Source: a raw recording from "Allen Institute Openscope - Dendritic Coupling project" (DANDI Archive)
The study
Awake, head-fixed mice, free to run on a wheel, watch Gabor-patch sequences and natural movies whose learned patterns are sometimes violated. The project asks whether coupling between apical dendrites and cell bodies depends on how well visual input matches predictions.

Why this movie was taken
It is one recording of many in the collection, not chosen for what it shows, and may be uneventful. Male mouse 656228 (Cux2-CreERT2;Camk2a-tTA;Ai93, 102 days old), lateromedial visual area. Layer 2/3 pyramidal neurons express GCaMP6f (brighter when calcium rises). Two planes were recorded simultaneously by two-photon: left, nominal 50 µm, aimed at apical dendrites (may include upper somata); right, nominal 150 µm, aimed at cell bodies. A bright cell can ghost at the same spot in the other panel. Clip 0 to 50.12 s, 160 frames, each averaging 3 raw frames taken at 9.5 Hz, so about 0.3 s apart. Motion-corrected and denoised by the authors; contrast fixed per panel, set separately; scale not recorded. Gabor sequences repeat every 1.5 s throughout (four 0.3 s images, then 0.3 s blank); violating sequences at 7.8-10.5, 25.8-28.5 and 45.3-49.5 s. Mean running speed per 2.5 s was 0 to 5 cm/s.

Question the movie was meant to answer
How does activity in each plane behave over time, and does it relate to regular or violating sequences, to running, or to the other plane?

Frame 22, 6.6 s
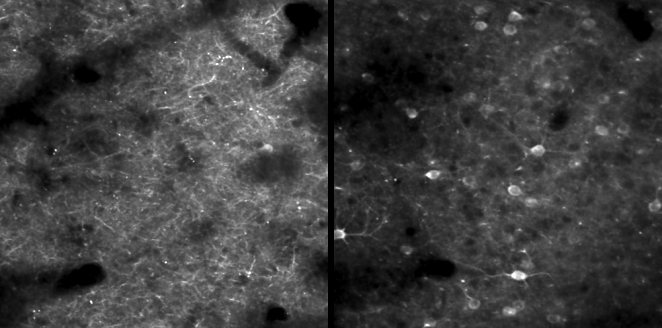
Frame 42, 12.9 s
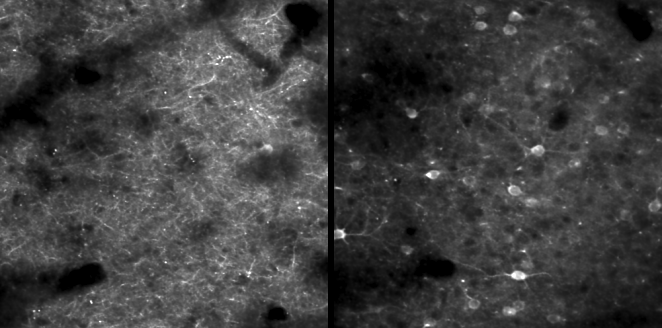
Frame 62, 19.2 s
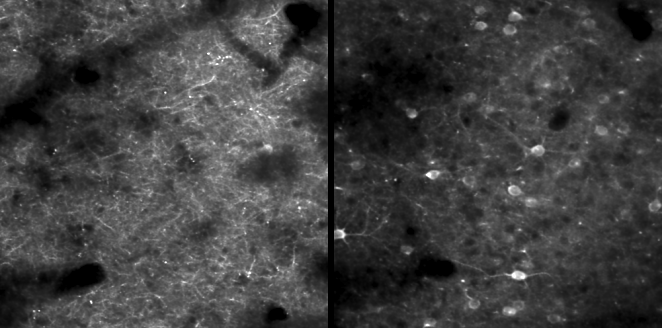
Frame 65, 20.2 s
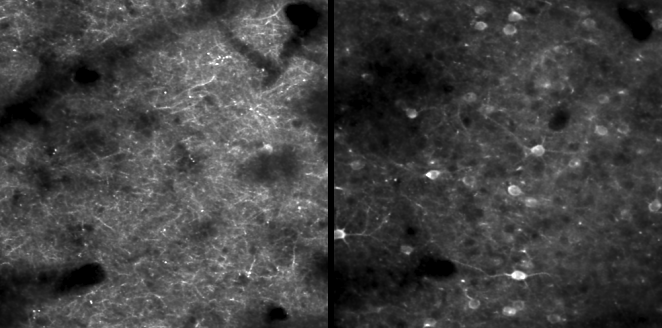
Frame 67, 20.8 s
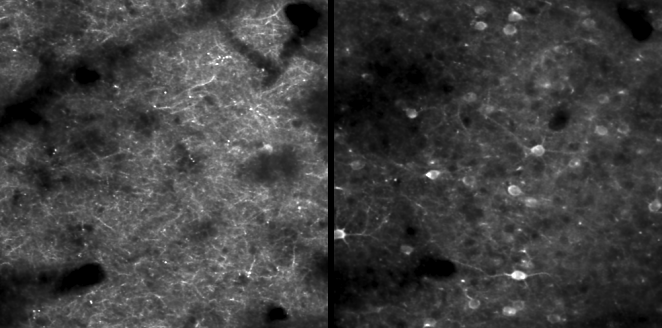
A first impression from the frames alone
A sporadically firing soma always peaks at the same phase of the sequence. The notes treat this cell's bursts (peaks near 3.5, 5.0, 27.4, 29.0, 31.8, 35.0 and 49.8 s) as unlocked. The violation windows last 2.7, 2.7 and 4.2 s, which equal one or two full sequences plus four images, so their starts should mark sequence onsets (7.8, 25.8 and 45.3 s, then every 1.5 s). On that clock all seven peaks fall about 0 to 0.25 s after a sequence onset, although most sequences evoke nothing. Two rises can be placed in the notes: rest at 28.4 s, rising at 28.7 s; steady at 49.5 s, jumping at 49.8 s. The cell therefore probably fires around the end of the blank or the return of the first image. Candidates are a receptive field under the first image's patches with orientation deciding which sequences work, a response to the blank or to the fourth image's offset, or anticipation of the next sequence. It also explains the supposed violation-offset bursts at 29.0 and 49.8 s as ordinary firing at this phase. The test was made after seeing the data, and 0.3 s frames blur the order.

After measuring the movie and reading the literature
One neuron fires only at sequence start
In this 50-second clip a nerve cell in a mouse's visual cortex that seemed to fire at random brightened only around the start of a repeating picture sequence, on about one repeat in five; other cells also keep time with the sequence, and the likely but untested reason is that the cell sees the first picture and prefers certain line angles.

What cannot be tested comes first. Image orientations, exact timestamps and the whole session are not supplied, so the cause of this cell's timing is inference. The timing itself is seen.

A sharp layer 2/3 soma in the lateromedial area, beside a blurred glow with a different time course (correlation 0.26), gives seven transients above 0.1 dF/F. All 7 of 7 rise around a sequence onset (R 0.95). A null that shuffles and jitters its intervals gives p about 1e-4, and the first two events predict the phase of the other five within 0.15 s. The period scan peaks at 1.50 s. Without surround subtraction 9 of 10 events keep the phase, so 'always' depends on removing the glow. The clock inferred by the first reader fits the published predecessor design, where violations last multiples of 1.5 s.

It is not unusual among cells active enough to test. After merging correlated ROIs, 5 of 5 in this clip, 6 of 8 in the same mouse a week later, and 4 of 12 and 3 of 14 in two other mice lock at 1.5 s; 0 of 6 do in the same mouse's natural movies. Against this, the fifth movie, with regular Gabors, shows 0 of 2, and the group peak at 1.50 s is narrow in two mice. Most cells fire too rarely to test: only 2 of 25 hand-placed ROIs had four events.

The preferred reading is a response to the first image, gated by orientation. Published stimuli of this family fix patch positions in a session and draw one of four mean orientations per sequence. The cell answered 7-8 of 34 onsets, compatible with a quarter, but 4-14 would be too. The presumed same soma a week later had three events and no lock; redrawn positions could explain that, yet its neighbour stayed locked. Fitted onsets average 0.02-0.16 s after the image, but single fits span -0.06 to +0.34 s, and frame labels are ambiguous by about 0.15 s; calibration failed. A blank response or anticipation remains possible. Two of three post-violation sequences were effective, chance 0.10.

Could processing have made it? Three-frame averaging blurs timing and can hide small events; denoising may suppress weak responses, making the cell look more all-or-none. Gamma was undone, but one peak frame is saturated. The 50 s excerpt limits the count. None of these should create a 1.5 s phase that differs between cells and is missing in natural movies.

The nearest paper opened, PMC10192216, describes sequence-aligned responses to the same design. Only this instance is added. Sorting the full session at 9.5 Hz by orientation would decide.

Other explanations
(1) D-offset or blank response (about 12%): needs 0.32-0.46 s latency on the frame-start reading; reduced by up to about 0.15 s on the other reading (inference). Not excluded. (2) Learned anticipation (about 7%): some single-event fits precede onset (down to -0.06 s), and centre-labelled frames would move the means to about -0.14 to 0 s. No omission in the clip, so untested. (3) Violation-offset signal (about 5%): 2 of 3 first sequences after a violation were effective, chance 0.10; the other 5 of 7 events have no preceding violation. (4) Chance (<1%): a check nulls, a check period scan. (5) Light leak, motion or aliasing (<2%): 24 flat cycles and different phases in other ROIs argue against; see a check. (6) Glow contamination (about 2%): the glow's dendrite locks near 0.55 s, and all 7 events survive subtraction. (7) Running or arousal deciding which sequences work (about 2%): only 2.5 s means exist; events fall in bins from 0 to 5 cm/s; no formal test.

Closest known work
Nearest: PMC10192216 (opened): same 1.5 s A-B-C-D-G Gabor design in L2/3 somata and dendrites; text says many ROIs respond to stimulus onset and Fig. 5a caption describes sequence-aligned traces of consistently responsive ROIs. Differs: separate mice and single-plane recordings; the passages read do not say which image drives a cell or how often it fails. PMC10860604 (opened in passages): same stimulus, sequence-aligned example ROIs (Fig. 4A), focus on violation indices. PMC10849505 (opened in passages): V1 L2/3, four-grating sequences, cells classed as selective for an element or gray. PMC12803279 (not opened; abstract): five-item sequences and context in V1. Left as new: only this cell's timing in this clip, an instance of a known kind.

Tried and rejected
Glow contamination: subtraction keeps all 7 events. Coincidental rhythm: period scan and interval-shuffle null. Hidden small response in non-event sequences: at most 0.018. Clock calibration on the 9.8 s switch in rec_15985228: failed, no clear transient. Pixel-jump histograms: excess near onset in rec_15985036, main and less clearly rec_15984074 and rec_15984218; none in rec_15985228. Same-cell tracking by geometry: plausible, no lock. Earlier ROI counts included several dendrite ROIs that merge with one another; replaced by merged counts. Hand-placed ROIs: only 2 of 25 in the main movie had 4 or more events, so most cells are untestable.

